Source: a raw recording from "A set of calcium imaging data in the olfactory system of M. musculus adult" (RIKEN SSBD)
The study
The authors use in vivo two-photon GCaMP imaging of sensory neurons, their axon terminals, and mitral/tufted cells in adult mice to compare activity during nasal airflow (natural breathing, artificial sniffing or continuous flow) and during odors at several dilutions.

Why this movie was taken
It is one trial of a series pairing benzaldehyde or valeraldehyde (1:100) with periodic or continuous airflow. Here, from the file labels, it is valeraldehyde 1:100 with continuous airflow replacing sniff pulses; the odor itself may be pulsed. The tissue is olfactory bulb, inferred to be mitral/tufted cell dendrites in glomeruli; GCaMP variant not recorded. Both panels show the same 509 x 24 µm strip. Top: gray fluorescence. Bottom: dF/F against the 47-52 s mean (black no change; red +30%, yellow +80%, white +150% or more; blue -25%, cyan -50%), blurred by 4 µm. 207 frames, 0.106 s apart, each the mean of 3 scans, cover 47.0-68.8 s of a 76 s recording. Odor time is not recorded; about 54 s is inferred from other sampled trials. There is no breathing trace and no motion or bleaching correction, so tissue shifts can mimic signal changes. The trial was not chosen for its content and may be uneventful.

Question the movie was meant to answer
Does fluorescence along the strip change around the presumed odor time under continuous airflow, and if so where, when and in which direction?

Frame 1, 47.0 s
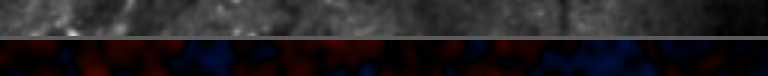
The strip probably crosses several glomeruli of the olfactory bulb, where mitral and tufted cells spread their apical dendrites. In the bulb generally, sensory axons carrying one receptor type converge on each glomerulus and release glutamate onto these dendrites, while periglomerular and granule cells inhibit them. Depolarisation opens calcium channels and NMDA receptors, and GCaMP brightens as it binds the incoming calcium, lagging and smoothing the spikes. Breathing normally delivers odor in pulses, and many sensory neurons also respond to air pressure itself, so sniffing gives the bulb a rhythm. Steady airflow removes that rhythm from the input and may let receptors and synapses adapt. The trial asks whether valeraldehyde then excites some glomeruli, suppresses others, or changes little.

At present the dendrites appear to be at rest, before the presumed odor time near 54 s. Resting GCaMP signal shows uneven neuropil with a few brighter spots, perhaps dendrites or small somata, and darker gaps that could be vessels. Weak patches above and below baseline alternate along the strip, with no glomerulus-sized region strongly active. Because this frame belongs to the baseline average, these patches could be spontaneous activity, photon noise or slight tissue movement; one frame cannot separate them.

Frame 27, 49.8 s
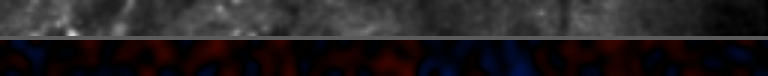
The dendrites stay near rest under the steady airflow, and no glomerulus holds its calcium above or below baseline. The weak dF/F patches reverse sign within about half a second and move between sites. Much of the strip dips slightly near 48.0 s and is slightly raised around 48.8 s, with no lasting shift by 49.8 s. A strong burst in one glomerulus would be expected to fill its tuft and fade over several hundred milliseconds as calcium is pumped out and GCaMP releases it, so these reversals favour photon noise or small focus shifts. The bright spots and dark gaps stay in place, arguing against large sideways movement.

Weak shared input, such as residual airflow or breathing drive, remains possible, but nothing here shows a regular rhythm. Mitral and tufted cells could also be firing sparsely, with too little calcium entry to stand out. This flicker sets the level any valeraldehyde response must exceed.

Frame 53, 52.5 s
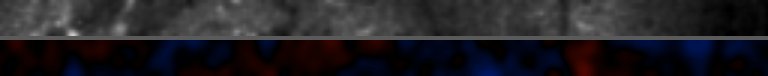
The dendrites remain near rest under steady airflow, still before the presumed odor time, and no whole glomerulus gains or loses calcium lastingly. A stretch of dim neuropil before the narrow dark gap rises weakly at 51.1 s but is partly below baseline by 51.6 s. That could be a small shared depolarisation in a few tufts, yet it is no stronger than the earlier flicker.

The neuropil just beyond the gap is the one site to watch: it is weakly raised at 51.6 s, patchy at 52.1 s and raised again at 52.5 s. Mitral or tufted cells there may be firing sparsely, but if the gap is a vessel, slight movement of its edge would give the same signal. The dips at the dimmest end at 52.1 and 52.5 s are poor evidence for inhibition, because few photons there make dF/F noisy.

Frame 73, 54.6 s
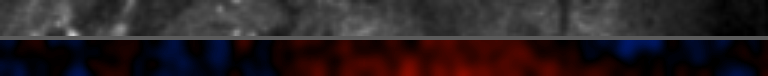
Mitral and tufted cell dendrites in the middle of the strip may be starting to respond to valeraldehyde. At 54.6 s calcium signal rises by only about 6-8% across some 200 µm of neuropil, from the broader dark gap to around the narrow one, while the regions on either side stay mixed. Mouse glomeruli have a median effective diameter near 78 µm (PMC12686850), so this could span several tufts sharing excitation, from their own receptor input or through external tufted and mitral cell networks. The rise is small, but broader and more even than the earlier flicker and near the presumed odor time; its persistence is untested.

Just before, from about 54.0 to 54.4 s, the tissue shifts sideways by roughly 1 µm: bright processes move, giving paired gains and losses along their edges. That is movement, not firing, perhaps a sniff or startle. The processes are back in place by 54.6 s, so sideways shift explains the broad rise poorly, though a focus change could contribute.

The site beyond the narrow gap fell below baseline by 52.8 s, so its earlier rise was probably flicker.

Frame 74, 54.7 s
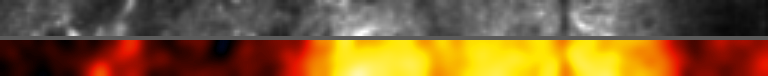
Mitral and tufted cell dendrites through the middle of the strip now respond strongly, most likely to valeraldehyde. Within a single frame, about 0.1 s, calcium signal in the central tufts climbs from roughly +8% to +80-90% over about 240 µm, far above the earlier flicker. Processes brighten in place, so the weak rise at 54.6 s now looks like the true onset, and a focus change is a poor explanation.

The neuropil beyond the narrow gap was near or below baseline a frame ago and has jumped to about +60%, so it joined slightly later or rises more slowly. Slightly weaker bands divide the active stretch into patches of about 70-90 µm, consistent with neighbouring glomeruli. Their near-synchrony suggests shared timing of receptor input, probably amplified within each glomerulus by external tufted cells.

The flanks rise only weakly, apart from a bright process on one side; this may be weaker input or out-of-focus light. No region shows clear suppression.

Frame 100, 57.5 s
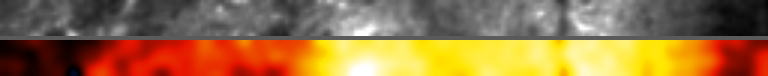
Mitral and tufted cell dendrites now fire in a rapid train of bouts, not one steady response to the presumed valeraldehyde. The central tufts and the one beyond the narrow gap peak together near 54.95, 55.5, 56.1, 56.75 and 57.4 s, about 0.6 s apart, at roughly +105-145%, and fall to about +35-90% between peaks, so each bout needs new calcium entry. No such rhythm preceded the odor. The interval matches the artificial sniff used in the periodic trials of this series, so valeraldehyde is probably pulsed into the steady airflow, though breathing is not excluded.

A further tuft, about 80 µm wide, joins on the far side of the broader gap inside a sharp oblique border. It starts about 0.1 s after the central tufts, reaches about +125% at 55.06 s, then collapses to +35% by 55.5 s and afterwards reaches only about +35-45%. Such a large first bout and weak later ones suggest a separate glomerulus whose input adapts or recruits periglomerular inhibition.

The inner flank rises to about +45% and decays smoothly with hardly any bouts, perhaps out-of-focus or slowly driven dendrites. The outermost flank stays near baseline, arguing for selective activation over a field-wide focus change.

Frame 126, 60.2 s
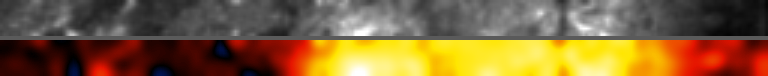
Mitral and tufted cell dendrites keep the 0.6 s train of bouts, probably one per odor pulse, and each tuft keeps its own size and timing. The central tufts and the one beyond the narrow gap peak together near 58.0, 58.55, 59.2 and 59.8 s at about +95-120% and fall to roughly +30-60% between peaks. Each fall takes only about 0.2-0.3 s, so the drive must pause between pulses and the dendrites clear calcium quickly. The rhythm is faster than typical resting breathing would require as a coincidence: it equals the artificial-sniff interval of the periodic trials, which favours the stimulus as the shared clock.

The brief tuft follows every bout but peaks about 0.1 s after the central tufts, so it is still low at 60.2 s while they rise. Its peaks are only about +20-35% and slowly shrink, never regaining the height of its first bout. Lasting receptor adaptation, or sustained periglomerular inhibition, therefore fits it well; weaker or slower receptor input could explain the lag. The strong tufts lose only a little height from bout to bout, so they adapt far less. The tiny near-baseline spot inside the brief tuft is too local to show suppression of the glomerulus.

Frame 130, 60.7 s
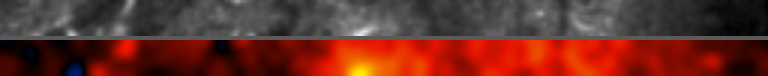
Mitral and tufted cell dendrites finish another bout, the tenth since onset, as the excitation reaching all the tufts pauses. The central tufts and the one beyond the narrow gap peak together near 60.36 s at about +95-115%, close to 0.6 s after the previous peak, and drop to roughly +25-40% by 60.7 s. Falls between earlier bouts were equally fast, so brisk calcium clearance after each pulse suffices, perhaps helped by inhibition that cuts firing short; no focus change is needed.

One bright process in the central tuft nearest the broader gap still holds about +70%. It had reached about +150%, so it probably starts from a higher calcium load rather than clearing it more slowly.

The brief tuft reaches only about +24% at 60.46 s, about 0.1 s after its neighbours, then falls to +10%. It keeps the same lag it showed in earlier bouts and holds its calcium while the central tufts decline, so their scattered light explains it poorly. Slower or weaker receptor input, or delayed external tufted cell drive, could set this lag.

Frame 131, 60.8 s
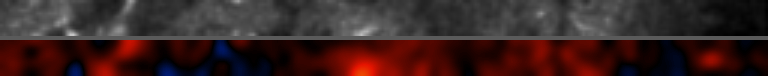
Mitral and tufted cell dendrites are now nearly back to resting calcium, because the drive behind the last bout has paused or ended. Within about 0.1 s, the central tufts and the one beyond the narrow gap fall from roughly +25-40% to about +5-15%. The persistent bright process drops from about +70% to +33%, so it too is clearing calcium, just from a higher load. In earlier bouts calcium had already turned upward about 0.4 s after each peak, and that upturn is absent now, so a next odor pulse may be late or missing.

The step lies on the same smooth decay that followed the 60.4 s peak, with a time constant near 0.3 s, as expected when calcium entry stops and GCaMP releases its calcium. The outermost flank did not dim, which argues against a uniform loss of light.

Parts of the brief tuft, and patches at the dim end, slip below baseline. Periglomerular inhibition could do this in the tuft, but such small, single-frame dips do not establish suppression.

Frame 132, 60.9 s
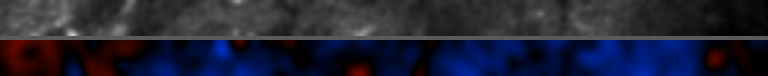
Mitral and tufted cell dendrites in every tuft that took part in the last bout now slip just below resting calcium, instead of starting the next bout. Within about 0.1 s, the brief tuft, the central tufts and the one beyond the narrow gap go from slightly raised to roughly 2-10% below it. The outermost flank, which never joined the bouts, stays weakly raised. That match to the active tufts fits a rebound: granule and periglomerular cells recruited by the bouts may outlast the excitation and silence the spontaneous firing that sets resting calcium. Loss of tonic receptor drive would look the same.

The crossing continues the smooth decay from the last peak without any extra step, so calcium clearance towards a floor below the earlier rest accounts for its speed. The bright spots hold their places, so sideways movement does not explain it.

The persistent process keeps a small raised core, still clearing its higher load. By the 0.6 s rhythm, calcium should now be near its next peak, so a pulse appears to have been missed. This is the first broad dip after a bout, but it counts as suppression only if it lasts or recurs.

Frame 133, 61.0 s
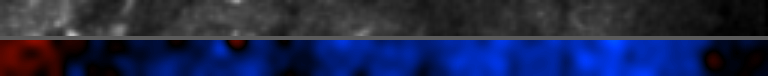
Mitral and tufted cell dendrites sink further below resting calcium, so the dip is no longer a one-frame event. Over about 0.1 s, the brief tuft falls to about 8% below baseline, and the central tufts and the one beyond the narrow gap to about 13-18% below. The persistent process has now lost its raised core, so its extra calcium has cleared.

The tufts with strong bouts dip deeper than the brief one, as expected if granule and periglomerular cells, recruited in proportion to firing, now silence them. Loss of the excitation that sustains spontaneous firing could add to this. The inner part of the flank also slips to or below baseline, leaving only its outermost end raised. That inner part had been raised during the bouts, so its fall still fits the active regions, though a tilted focus shift remains possible.

With bouts 0.6 s apart, the next one should be peaking about now. Calcium is still falling in every tuft, so the train of odor pulses has probably stopped after ten bouts.

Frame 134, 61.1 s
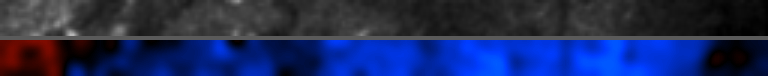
Mitral and tufted cell dendrites lose more calcium signal: the central tufts and the one beyond the narrow gap reach about 20-23% below rest, and the brief tuft about 11% below. The outermost flank stays raised. The dip has now lasted about 0.3 s and is deepest where the bouts were strongest and longest. That pattern fits suppression scaled to earlier activity: granule and periglomerular cells may still be releasing GABA, or the dendrites may have lost input that kept them firing spontaneously under steady airflow. Out-of-focus light could also mute rises and dips alike where fewer labelled dendrites lie in focus, so the match alone does not prove a causal link.

The fall is slowing smoothly in all tufts, as calcium relaxes towards a new lower level. Slow bleaching cannot explain such a quick, patterned drop, and the bright processes hold their places to within a micrometre, so sideways movement explains it poorly. No tuft shows a new bout, although one was due at about 61.0 s.

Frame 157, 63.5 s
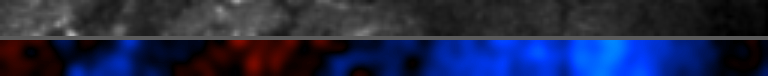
Mitral and tufted cell dendrites enter a prolonged suppression after the bouts, then recover tuft by tuft. The central tufts and the one beyond the narrow gap sink to about 30-33% below rest by 61.7-62.2 s. The brief tuft dips only to about 13% below, is back near baseline by 62.2-62.7 s and reaches about +7% by 63.1 s. The central tuft nearest it climbs to about 6% below rest by 63.5 s, as its bright process strengthens in place. The other central tufts recover only partly, to about 20% below, and the tuft beyond the gap stays lowest, near 24% below.

This staggered recovery follows tuft borders, while the outermost flank stays weakly raised, so a focus shift is now a poor main explanation. Lasting inhibition, calcium-activated potassium currents or adapted airflow input could each silence tonic firing. In other mice, suppressed calcium in these cells was nearly always matched by suppressed glutamate input (PMC8059884), so reduced excitation deserves weight. The brief tuft's slight overshoot may be rebound firing. No tuft resumes the 0.6 s bouts, so the odor pulses have probably stopped.

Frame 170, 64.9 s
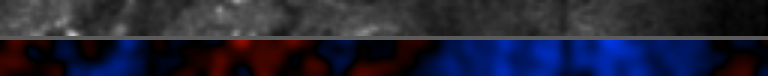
Mitral and tufted cell dendrites keep climbing slowly out of suppression, with no new bout, which supports the odor pulses having ended. The tuft beyond the narrow gap recovers from about 24% to 12% below rest, and the central tufts beside that gap from about 20% to 11% below. The central tuft nearest the broader gap sinks slightly again around 63.7-63.9 s, then reaches baseline with small raised patches by 64.9 s.

This recovery takes seconds, too slow for GCaMP decay or a single GABA-A synaptic event. Continuing inhibition, GABA-B effects on sensory terminals, slow potassium currents or adapted airflow input could hold tonic firing down.

The brief tuft stays slightly raised, at roughly +4-10%, for over a second, so the rebound burst I suggested fits less well than sustained firing or slow focus drift. The inner flank remains weakly below rest, about 6-9%. It had a sustained, almost bout-free rise during the odor, so its dip can follow its own earlier activity or that of out-of-focus dendrites; lateral inhibition or drift may add to it.

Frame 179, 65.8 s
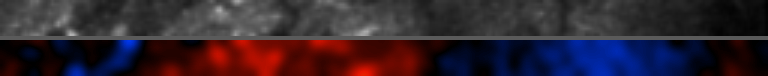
Mitral and tufted cell dendrites move further apart: the brief tuft goes above its resting calcium level while the tufts with the strongest bouts stay suppressed. The brief tuft climbs to about +15% by 65.3-65.4 s, eases, then rises again by 65.8 s. The central tuft nearest the broader gap hovers near or just above baseline until 65.6 s, then reaches about +13%, with its bright process strengthening in place to about +23%.

The other central tufts and the one beyond the narrow gap stay about 11-17% below rest until 65.7 s, so the steady climb I described had stalled. At 65.8 s those central tufts jump to about 4% below baseline, and the one beyond the gap rises less. A weak shared excitation, perhaps from residual airflow or returning tonic input, could lift them together. It is brief so far, so a focus shift remains possible, though the inner flank stays below rest. It is far weaker than the earlier bouts and does not show that the odor pulses resumed.

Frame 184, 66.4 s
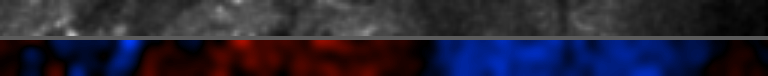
Mitral and tufted cell dendrites lose the weak shared excitation, and the suppression returns beneath it. The lift was not a one-frame event: the central tufts beside the narrow gap stay about 3-5% below rest for about 0.3-0.4 s, and the tuft beyond it eases to about 8-10% below rest. Between 66.2 and 66.4 s the central tufts sink again to about 14% below, while the tuft beyond the gap barely changes. The brief tuft and its central neighbour fade from about +13-14% to +5-6%, as expected if calcium is cleared after a small burst of firing.

Whatever holds down the strongest responders therefore still acts about 6 s after the last bout, favouring a slow process such as adapted tonic input or slow potassium currents over fast inhibition. A sharp border still separates the raised central tuft from its suppressed neighbour, as glomerulus-specific activity predicts. The quick drop at 66.3 s could include a slight focus shift. A stray sniff could explain the weak lift, but without a breathing trace that is a guess.

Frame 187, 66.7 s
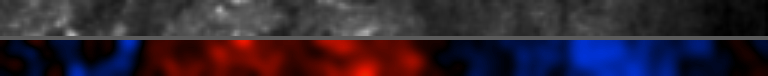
Mitral and tufted cell dendrites receive another weak shared excitation, which the most suppressed tuft does not visibly follow. Over about 0.3 s, calcium in the brief tuft rises from about +6% to +12%, and in its central neighbour from about +5% to +15%, strongest around bright processes that brighten in place. The central tufts beside the narrow gap rise with them, from about 14% to 5% below rest, so they can still be excited.

The tuft beyond the gap stays around 10-13% below, leaving a step at the gap. It may get too little of this input, or inhibition or slow potassium currents may still hold it down. That difference, and an inner flank still below rest, argue against a uniform focus shift, though a tilted one remains possible.

This lift follows the one at 65.8-66.0 s by about 0.8-0.9 s, so a weak rhythm is possible, but two events cannot establish it. It is slower than the 0.6 s odor bouts and far weaker, so odor pulses have probably not resumed.

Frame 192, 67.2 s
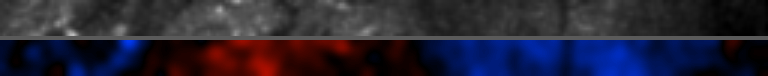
Mitral and tufted cell dendrites lose the second weak shared excitation, and suppression returns in the central tufts beside the narrow gap. Those tufts come closest to rest at 66.8 s, then sink over about 0.4 s to roughly 11% below it by 67.2 s. Their central neighbour falls from about +16% to +3%, in patches, so the border between them persists while both decline.

The tuft beyond the gap stays about 11-13% below rest throughout. It may receive a trace of the shared input, but any change is within the flicker.

The brief tuft still holds about +8-10%, changing little while both central regions decline. Its weak raised signal therefore seems partly independent of the shared lift: slow tonic firing after the odor could sustain it, and slow focus drift could contribute. This second lift faded much like the first, keeping a weak airflow or breathing drive possible.

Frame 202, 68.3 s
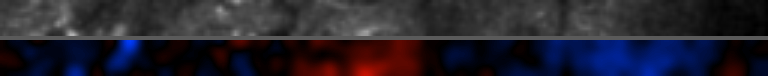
Mitral and tufted cell dendrites receive two more weak shared excitations, mainly in the central tufts. Those beside the narrow gap rise from about 11% below rest to 3% below by 67.6 s, sink to about 10% below by 68.0 s, then return to about 2% below at 68.3 s. Their central neighbour follows, peaking at about +13% near 67.7 s and again near +10%, strongest around its bright process. With the lifts at 65.8-66.0 and 66.8 s, that makes four about 0.65-0.85 s apart, so a weak rhythm is now better supported. It is slower and less regular than the odor bouts, and slower than the 2-4 Hz breathing reported in anesthetized mice (PMC7378796). Slow breathing, residual airflow or network activity could drive it; sideways movement does not follow it, though focus movement could contribute.

The brief tuft joins at 67.5 s, fades to near baseline by 67.9 s and does not follow at 68.3 s.

The tuft beyond the gap stays about 8-13% below rest, nearly 8 s after the last bout, consistent with slow suppression. The outermost flank remains within a few percent of its own baseline, so general bleaching explains little of this; drift could still add to it.

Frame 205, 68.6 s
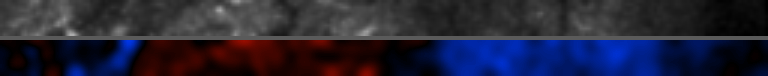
Mitral and tufted cell dendrites move in opposite directions as the latest weak excitation fades: the brief tuft gains a little calcium while the strongest odor responders lose some. Over about 0.3 s, the brief tuft climbs from near baseline to about +6%, filling to its oblique border. The central tufts beside the narrow gap fall steadily from about 2% to 14% below rest. Their raised neighbour dims last, from about +11% to +3%, mainly on the side facing them.

The brief tuft's gain is only two to three times the baseline flicker. If real, each tuft may take up the shared drive with its own delay, as glomeruli elsewhere respond at different phases of the sniff, or the brief tuft may be released from inhibition. Opposite changes exclude a uniform focus shift, but a tilted one could still produce them. The tuft beyond the gap stays about 10-12% below rest over most of its width, so the slow suppression, perhaps with drift added, persists about 8 s after the last bout.

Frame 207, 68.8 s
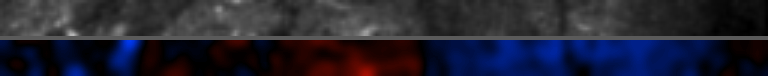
Mitral and tufted cell dendrites show only small, flicker-sized changes around the broader gap, while suppression continues in the strongest odor responders. The brief tuft falls from about +6% to patches around baseline over 0.2 s. Its central neighbour edges back to about +6%, right up to its sharp border with the suppressed tufts. Because the brief tuft's gain vanished so quickly, my delayed-response reading at 68.6 s was too strong; flicker or tilted focus movement could explain the exchange, though separate weak inputs remain possible.

The central tufts beside the narrow gap and the tuft beyond it stay about 9% below rest. The latter eases at 68.7 s, then partly dims again, so full recovery is not established.

Overall, the presumed valeraldehyde period brought ten tuft-specific bouts about 0.6 s apart, then suppression that was deepest where bouts were strongest and was still not gone after about 8 s. Adapted tonic input or slow inhibition probably contributes; drift is uncorrected, but the outermost flank ends within about 2% of its baseline, so bleaching is a minor factor.

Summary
Mitral and tufted cell dendrites probably gather odor input here within glomeruli, where sensory axons excite them and local interneurons inhibit them; GCaMP reports the resulting calcium entry. Under steady airflow the tufts stayed near rest until 54.0-54.4 s, when the tissue jerked briefly by about 1 µm. Calcium then rose faintly across the middle of the strip at 54.6 s and reached +80% or more by 54.7 s. The active tufts fired ten bouts about 0.6 s apart, peaking from 54.95 to 60.4 s. The central tufts and the one beyond the narrow gap peaked together, near +95-145%, with only modest decline. Another tuft started about 0.1 s later, reached +125% once, then followed each bout with a 0.1 s lag at only +20-45%. From 60.9 s calcium dropped below rest, reaching about 30-33% below by 62 s in the strongest responders. The brief tuft and its central neighbour recovered to or above rest; the others stayed about 5-15% below for most of the last few seconds to 68.8 s. Weak shared lifts, mainly in the central tufts, recurred after 65.8 s.

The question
Yes, but the movie answers it only partly. Fluorescence increases near the presumed odor time (54.6-54.7 s), strongly and repeatedly through the central tufts and beyond the narrow gap, strongly then weakly in the brief tuft, and little in the outermost flank. The frame at 57.5 s shows this pattern. A decrease follows, clear at 61.0 s and still confined mainly to the strongest responders at 66.4 and 68.8 s. Where, when and in which direction are therefore clear; a repeat trial gave nearly the same spatial pattern of rise and fall, without a jerk before onset. The cause is less certain. The 0.6 s bouts match the artificial-sniff interval of the periodic trials and were absent before onset, so pulsed odor is likely, but odor timing is inferred and there is no breathing trace or odor-free control. Bleaching explains little of the late decrease, because the outermost flank ends within about 2% of baseline; focus drift is uncorrected.

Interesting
1. The brief tuft answered the first pulse strongly and later ones at about a third or less of that height, always about 0.1 s behind its neighbours. Receptor adaptation or periglomerular inhibition could cut its later bouts. I am confident of the timing, which recurred in the repeat trial, but not of the mechanism. Imaging sensory terminals and dendrites together, with and without local GABA blockers, would separate these.

2. Suppression lasted about 8 s and was deepest where bouts were strongest. Slow potassium currents, GABA-B effects on sensory terminals or adapted airflow input could silence tonic firing; out-of-focus light could also make rises and dips shrink together. Confidence in the dip is good, in its cause moderate to low. A calcium-insensitive reference dye, varied odor strength, and airflow switched off would test this.

3. Late weak lifts came about every 0.65-0.85 s, slower and less regular than the 0.6 s odor bouts, so they are probably not continued pulses. Slow breathing or network activity could drive them. They did not track sideways movement, but focus movement is untested. Confidence is low, with only four clear lifts. Recording respiration, odor concentration at the nose and focus position would decide.

